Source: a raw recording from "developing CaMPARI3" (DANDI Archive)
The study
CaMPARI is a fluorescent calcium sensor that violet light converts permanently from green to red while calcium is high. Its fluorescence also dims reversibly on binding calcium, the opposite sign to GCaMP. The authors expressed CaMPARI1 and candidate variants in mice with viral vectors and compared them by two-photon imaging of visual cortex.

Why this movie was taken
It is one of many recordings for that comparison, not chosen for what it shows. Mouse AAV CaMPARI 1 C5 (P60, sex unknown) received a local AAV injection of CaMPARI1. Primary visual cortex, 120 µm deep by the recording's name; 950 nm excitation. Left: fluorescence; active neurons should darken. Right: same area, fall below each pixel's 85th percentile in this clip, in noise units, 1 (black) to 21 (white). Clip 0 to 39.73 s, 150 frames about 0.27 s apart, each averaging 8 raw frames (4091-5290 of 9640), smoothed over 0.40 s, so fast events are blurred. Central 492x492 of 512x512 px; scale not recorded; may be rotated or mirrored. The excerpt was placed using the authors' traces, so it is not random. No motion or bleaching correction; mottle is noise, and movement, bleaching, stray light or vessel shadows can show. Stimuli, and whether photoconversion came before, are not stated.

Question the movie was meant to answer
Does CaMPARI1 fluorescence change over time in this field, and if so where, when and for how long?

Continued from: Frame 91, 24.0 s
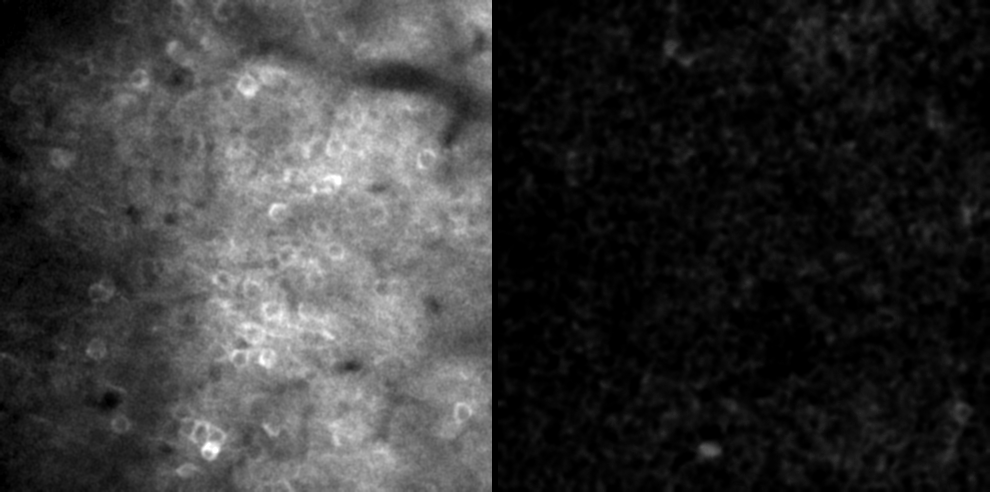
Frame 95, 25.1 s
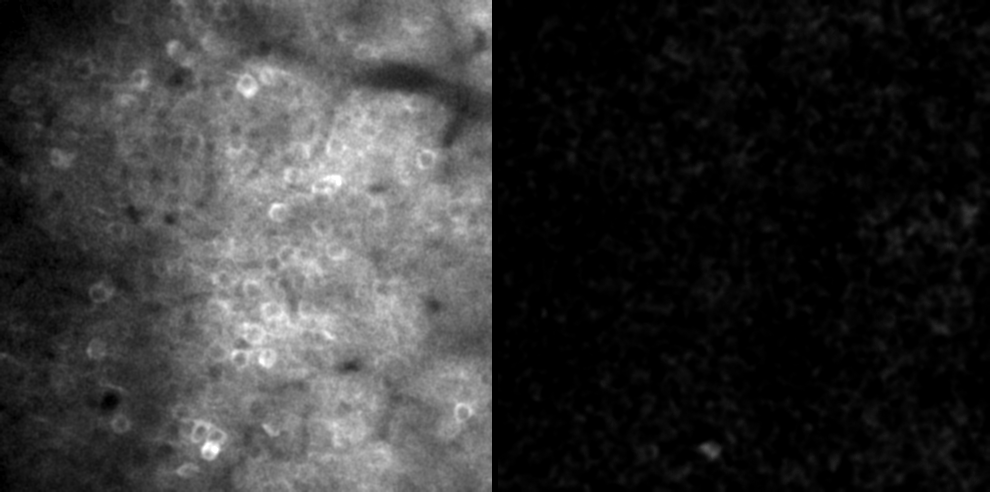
The filled neuron in the lower cluster stops deepening and begins to recover from its third dimming. Its compact deficit eases from about 5% to 3% by 25.1 s without clearing. If this is calcium, a short burst has probably ended and clearance is starting to win, from a smaller load than in the first episode. Its small dark interior stays visible as before, so nothing suggests that a focal shift produced the fall.

The right-edge neuron loses all but a trace of its ring-shaped deficit, nearly completing its recovery about 5 s after its abrupt onset. The soma up and to the left of the vessel-side cell also fades, to about 4%. A narrow patch at the far right margin, higher than that neuron, strengthens to about 7% near 24.5 s, then weakens; with no clear soma there, a process or the edge of a cell is possible. The whole field brightens again by more than 1%, and no new neuron clearly joins.

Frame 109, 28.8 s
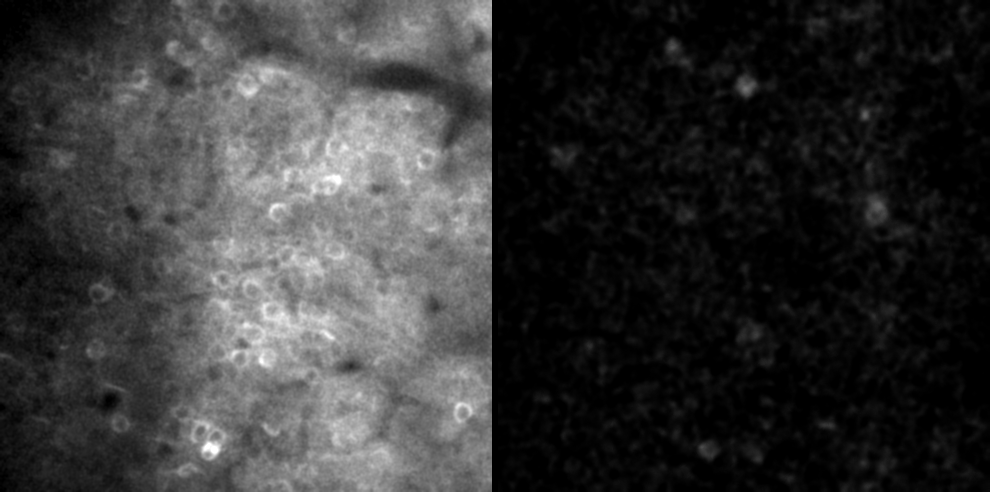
The field goes quiet, then several neurons dim nearly together. The filled neuron in the lower cluster completes its third recovery by about 26.4 s, consistent with calcium clearance, and few somata show a clear deficit at 26.9 s.

The soma up and to the left of the vessel-side cell is the exception, dimming again by about 5-6% from 26.7 s, well before the rest. At 28.3 s a weak ring appears around a dim soma right of mid-field; by 28.8 s it is about 6% down, joined by the vessel-side soma at about 8%, the left-edge soma at about 7%, and the filled cell and its right-hand neighbour at 5-6%. If this is calcium, a new, loosely synchronous burst is starting, with entry outpacing clearance. The dim soma's ring fits cytoplasmic sensor around a nucleus; a faint, broken streak runs from it toward a small spot nearer the vessel, possibly a dendrite.

The field dims by about 1% at the same time, far less than these cells, and the tissue stays in register, so neither a shared change nor movement explains this onset well.

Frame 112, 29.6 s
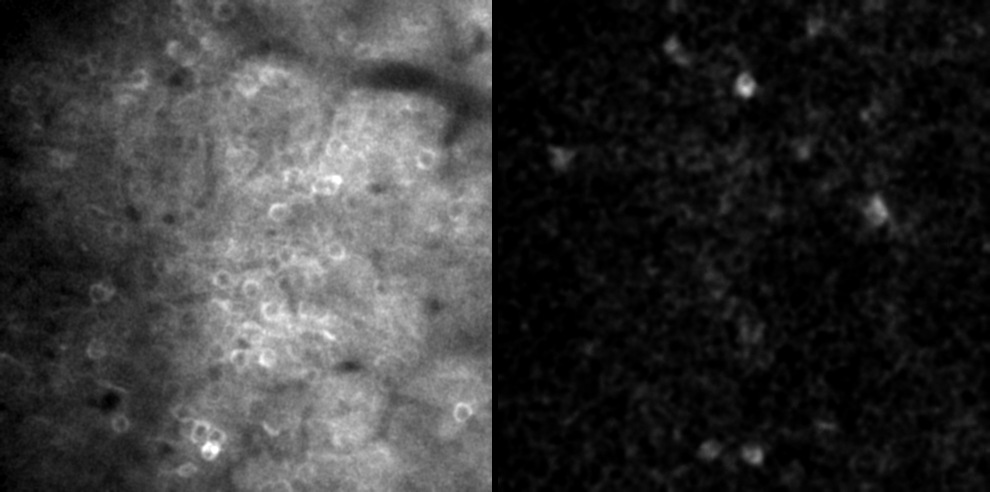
The new burst builds in several neurons at once. The soma beside the vessel deepens steadily to about 13% and becomes the strongest signal, and its deficit now has a slightly hollow centre, as expected for cytoplasmic sensor around a nucleus. The dim soma right of mid-field falls to about 10% by 29.3 s, then roughly holds. If this is calcium, continued firing keeps entry ahead of clearance in the first cell and nearer balance in the second.

The neuron right of the filled cell strengthens to about 12%, while the filled cell stops at about 6% and is already easing by 29.6 s, so the two again respond independently. The suspected dendrite fails to strengthen with its soma: the streak breaks up and the spot near the vessel fades, weakening that reading.

The left-edge soma falls to about 11%, nearly as deep as the vessel-side soma, although its dimness makes it fainter on the map. It has dimmed with that cell in each episode, so it is probably another active neuron. A faint patch below the vessel dims as well.

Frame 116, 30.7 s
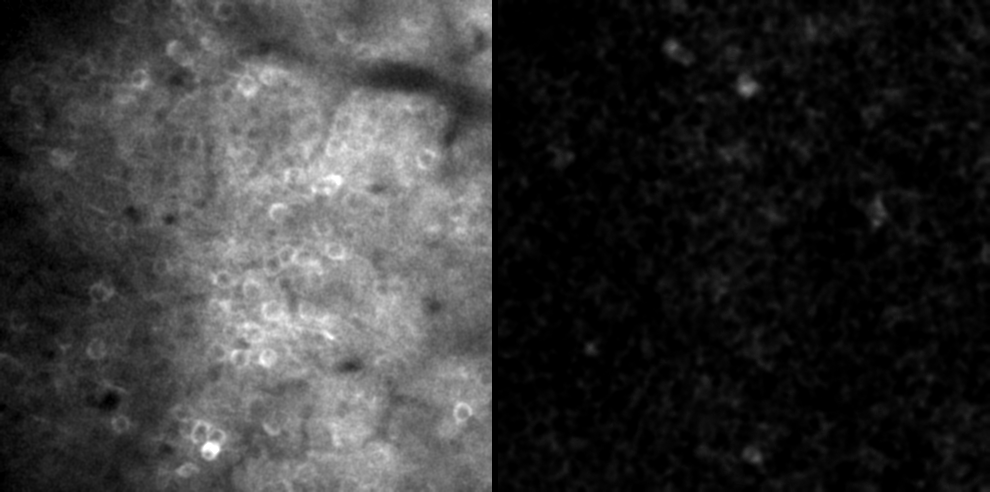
The burst ends and recovery takes over in nearly every cell, at different rates. The soma beside the vessel holds near its peak until about 30.1 s, then eases to about 9%; it remains the strongest signal at 30.7 s as its ring brightens. The dim soma right of mid-field has halved to about 5%, its deficit shrinking to a narrow remnant. The filled cell is close to baseline by about 30.1 s, while its right-hand neighbour, which dimmed more, is still about 7% down. If this is calcium, firing has probably slowed or stopped and clearance leads, with smaller loads clearing sooner.

The left-edge soma recovers to about 6% and the shallow field-wide fall eases too. The soma up and to the left of the vessel-side cell peaks later than the rest, at about 10% near 30.1 s, and has barely recovered by 30.7 s; that delay fits a separate response better than a shared return. A tiny spot on a ring toward the left edge, seen from about 30.1 s, is too weak to call activity.

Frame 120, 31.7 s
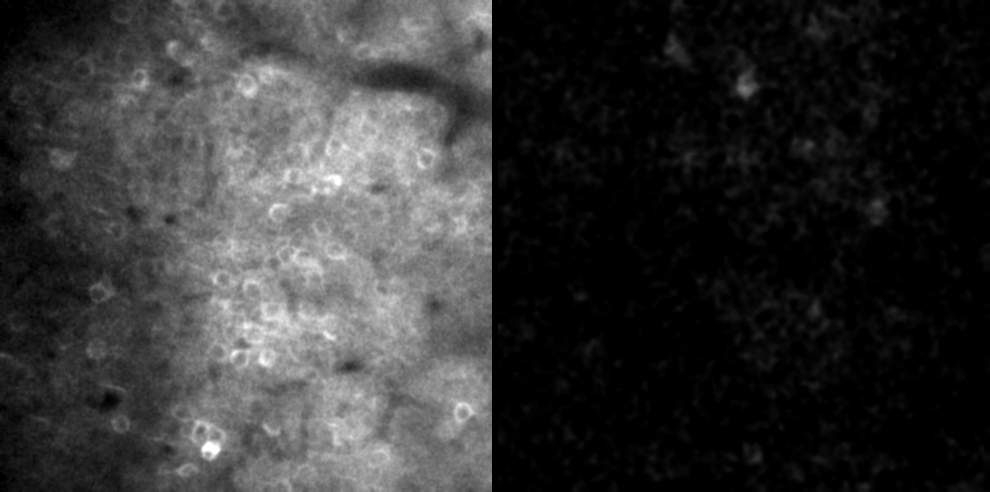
Recovery stalls in several neurons. The soma beside the vessel keeps easing until about 31.2 s, at about 7%, then its deficit strengthens to 9% by 31.7 s. If this is calcium, renewed firing is overtaking clearance. The dim soma right of mid-field keeps a remnant of about 5%, which broadens from a narrow streak into a rounder, soma-sized patch without deepening much. The neuron right of the filled cell likewise stops recovering and holds at about 6%, with a faint ring on the map, while the filled cell stays quiet. A slow tail of calcium release from the sensor could leave such residues, or low-rate firing could hold them there.

The soma up and to the left of the vessel-side cell keeps about 6%, although its weak patch changes outline from a compact spot to a wedge. Faint mottle reappears across the upper middle, and a small streak forms in the mid-field; neither fills a soma, and the tissue stays in register, so noise is the likeliest source. The tiny left-hand spot is gone, and no new neuron convincingly joins.

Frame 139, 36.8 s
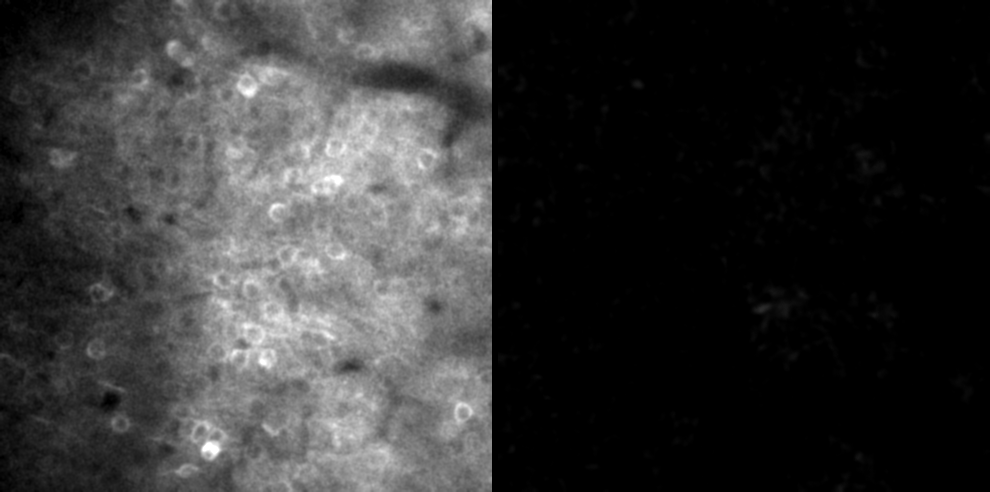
The last cellular responses end and the network falls quiet. The soma beside the vessel first strengthens its renewed deficit to about 12% at 32.3 s, supporting a brief second bout of firing. It then recovers quickly, from about 10% at 32.8 s to nothing by 33.9 s, about 5 s after the burst began. That is faster than purified CaMPARI1 releases calcium, with a time constant near 3.4 s (PMC6202339), so release is probably quicker in warm tissue, or some of this step is not calcium. The dim soma right of mid-field weakens from 31.7 s and is indistinct by 33.3 s. The neuron right of the filled cell holds about 6% until 32.8 s and then fades over the next 2 s, while the filled cell stays quiet.

From about 34.4 to 36.0 s no soma dims convincingly. Even the neuropil mottle nearly vanishes as the whole field returns to its bright level, so lower calcium throughout the tissue is possible, though less blood absorbing light would look the same.

By 36.8 s, faint streaks appear among the lower mid-field rings. They are too weak and too thin to suggest a new burst.

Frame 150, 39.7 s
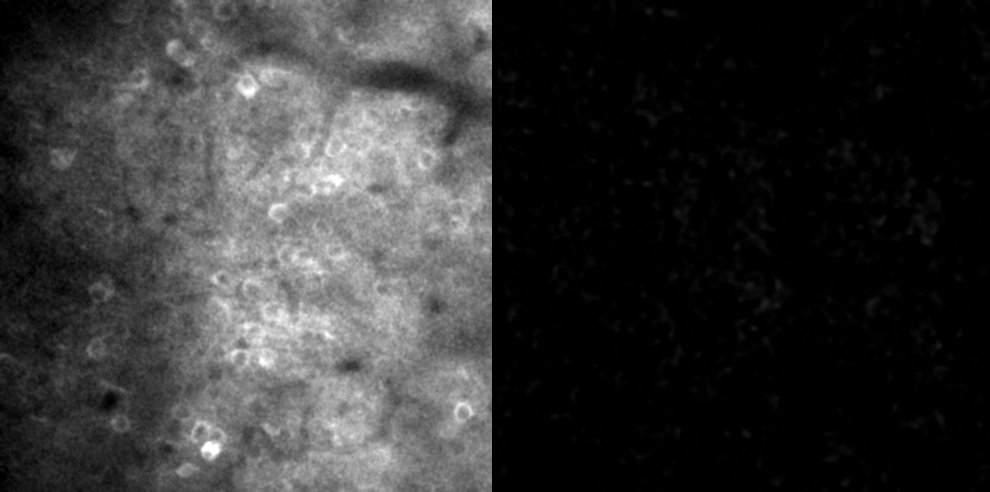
The network stays quiet to the end of the clip, with no new cellular response. The vessel-side soma, the filled cell and its right-hand neighbour, and the right-edge neuron all remain near their bright baselines, so any calcium entry is too small or brief to detect here. The faint streaks among the lower mid-field rings fade by 37.9 s without filling a soma, which weakens any reading of them as a new burst. Weak falls then flicker through the neuropil on the right from 37.9 to 39.2 s, changing place without building. The wider mottle at 39.7 s comes with a grainier image, so it is probably noise rather than network activity.

Across the clip, a few neurons dimmed repeatedly, for about 2 to 11 s, and then recovered. Their staggered timing and separate courses favour separate calcium responses slowed by clearance and sensor release. The tissue stayed in register and its fine structure hardly changed, so movement is unlikely to have produced the main falls, although tiny depth shifts cannot be excluded. The sustained recovery at the end argues against bleaching or permanent photoconversion as their main cause.

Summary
Neurons of upper visual cortex carry CaMPARI1 in their cytoplasm. Calcium entering during firing binds the sensor and dims it, and the cell brightens again as pumps and exchangers clear the calcium and the sensor releases it.

Most labelled neurons showed little beyond a shared fall, while a few dimmed repeatedly by about 4-19% relative to surrounding tissue. The filled cell in the lower cluster and the soma beside the vessel fell from about 4.0-4.8 s, with weaker falls in several somata toward the left, and both were back by about 15-15.7 s. A second episode from 16.3 s brought in a dim neuron right of the filled cell, then an abrupt response in the right-edge neuron from 20.3 to about 25 s. The filled cell dimmed again around 23.5-26.4 s. From 28.3 s the vessel-side soma, a dim soma right of mid-field, the left-edge soma and the lower pair dimmed loosely together, recovering by about 34-35 s. The field then stayed quiet.

The whole field also dimmed by up to about 5% during these episodes, nearly evenly over bright and dark tissue. Neuropil calcium could do this, but so could blood, as vessel dilation changes the brightness of calcium-blind GFP in mouse cortex (PMC12119086).

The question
Yes, fluorescence changes over time, reversibly and in a few cells. The movie answers this clearly for change, place and approximate timing, but only partly for its cause. The strongest evidence is the filled cell and vessel-side soma at 5.6-9.1 s, the vessel-side soma and the dim neuron right of the filled cell at 17.6-18.7 s, and the right-edge neuron at 20.5-22.1 s, whose ring nearly vanishes and returns. The vessel-side soma dims again at 28.8-30.7 s. Deficits lasted from about 2 s to 11 s. The tissue stayed in register and its fine structure hardly changed, so movement is an unlikely cause, though a tiny depth shift remains possible. The field-wide fall and the patch at the vessel's margin remain uncertain. Smoothing hides fast onsets, and without recorded spikes calcium is inferred.

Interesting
First, the filled cell stayed beyond half its deepest fall for about 9 s in its first response, longer than the vessel-side soma's 6-7 s, although both took about 11 s in all. High expression could buffer calcium and slow recovery, or it may simply have fired longer. I am confident of the difference, though the cell's brightness partly saturates the picture, and unsure of the cause. Simultaneous electrical recording would separate these.

Second, the neuron right of the filled cell is hardly brighter than its surroundings yet dims by about 15%. It may express little sensor, lie out of focus, or hold high resting calcium that keeps it dim. That it is a neuron is likely; the reason is a guess. A calcium-insensitive co-label and a depth stack would test it.

Third, the vessel-side soma and that neuron rose and fell closely together from about 16 to 34 s despite lying far apart, and the left-edge soma followed them, while the filled cell beside that neuron did not. Shared input or brain state could link them; movement or a field-wide change explains this poorly. I am fairly confident that they moved together here, but three episodes are few. Longer recordings with pupil and running measurements, tested against shuffled traces, would help.

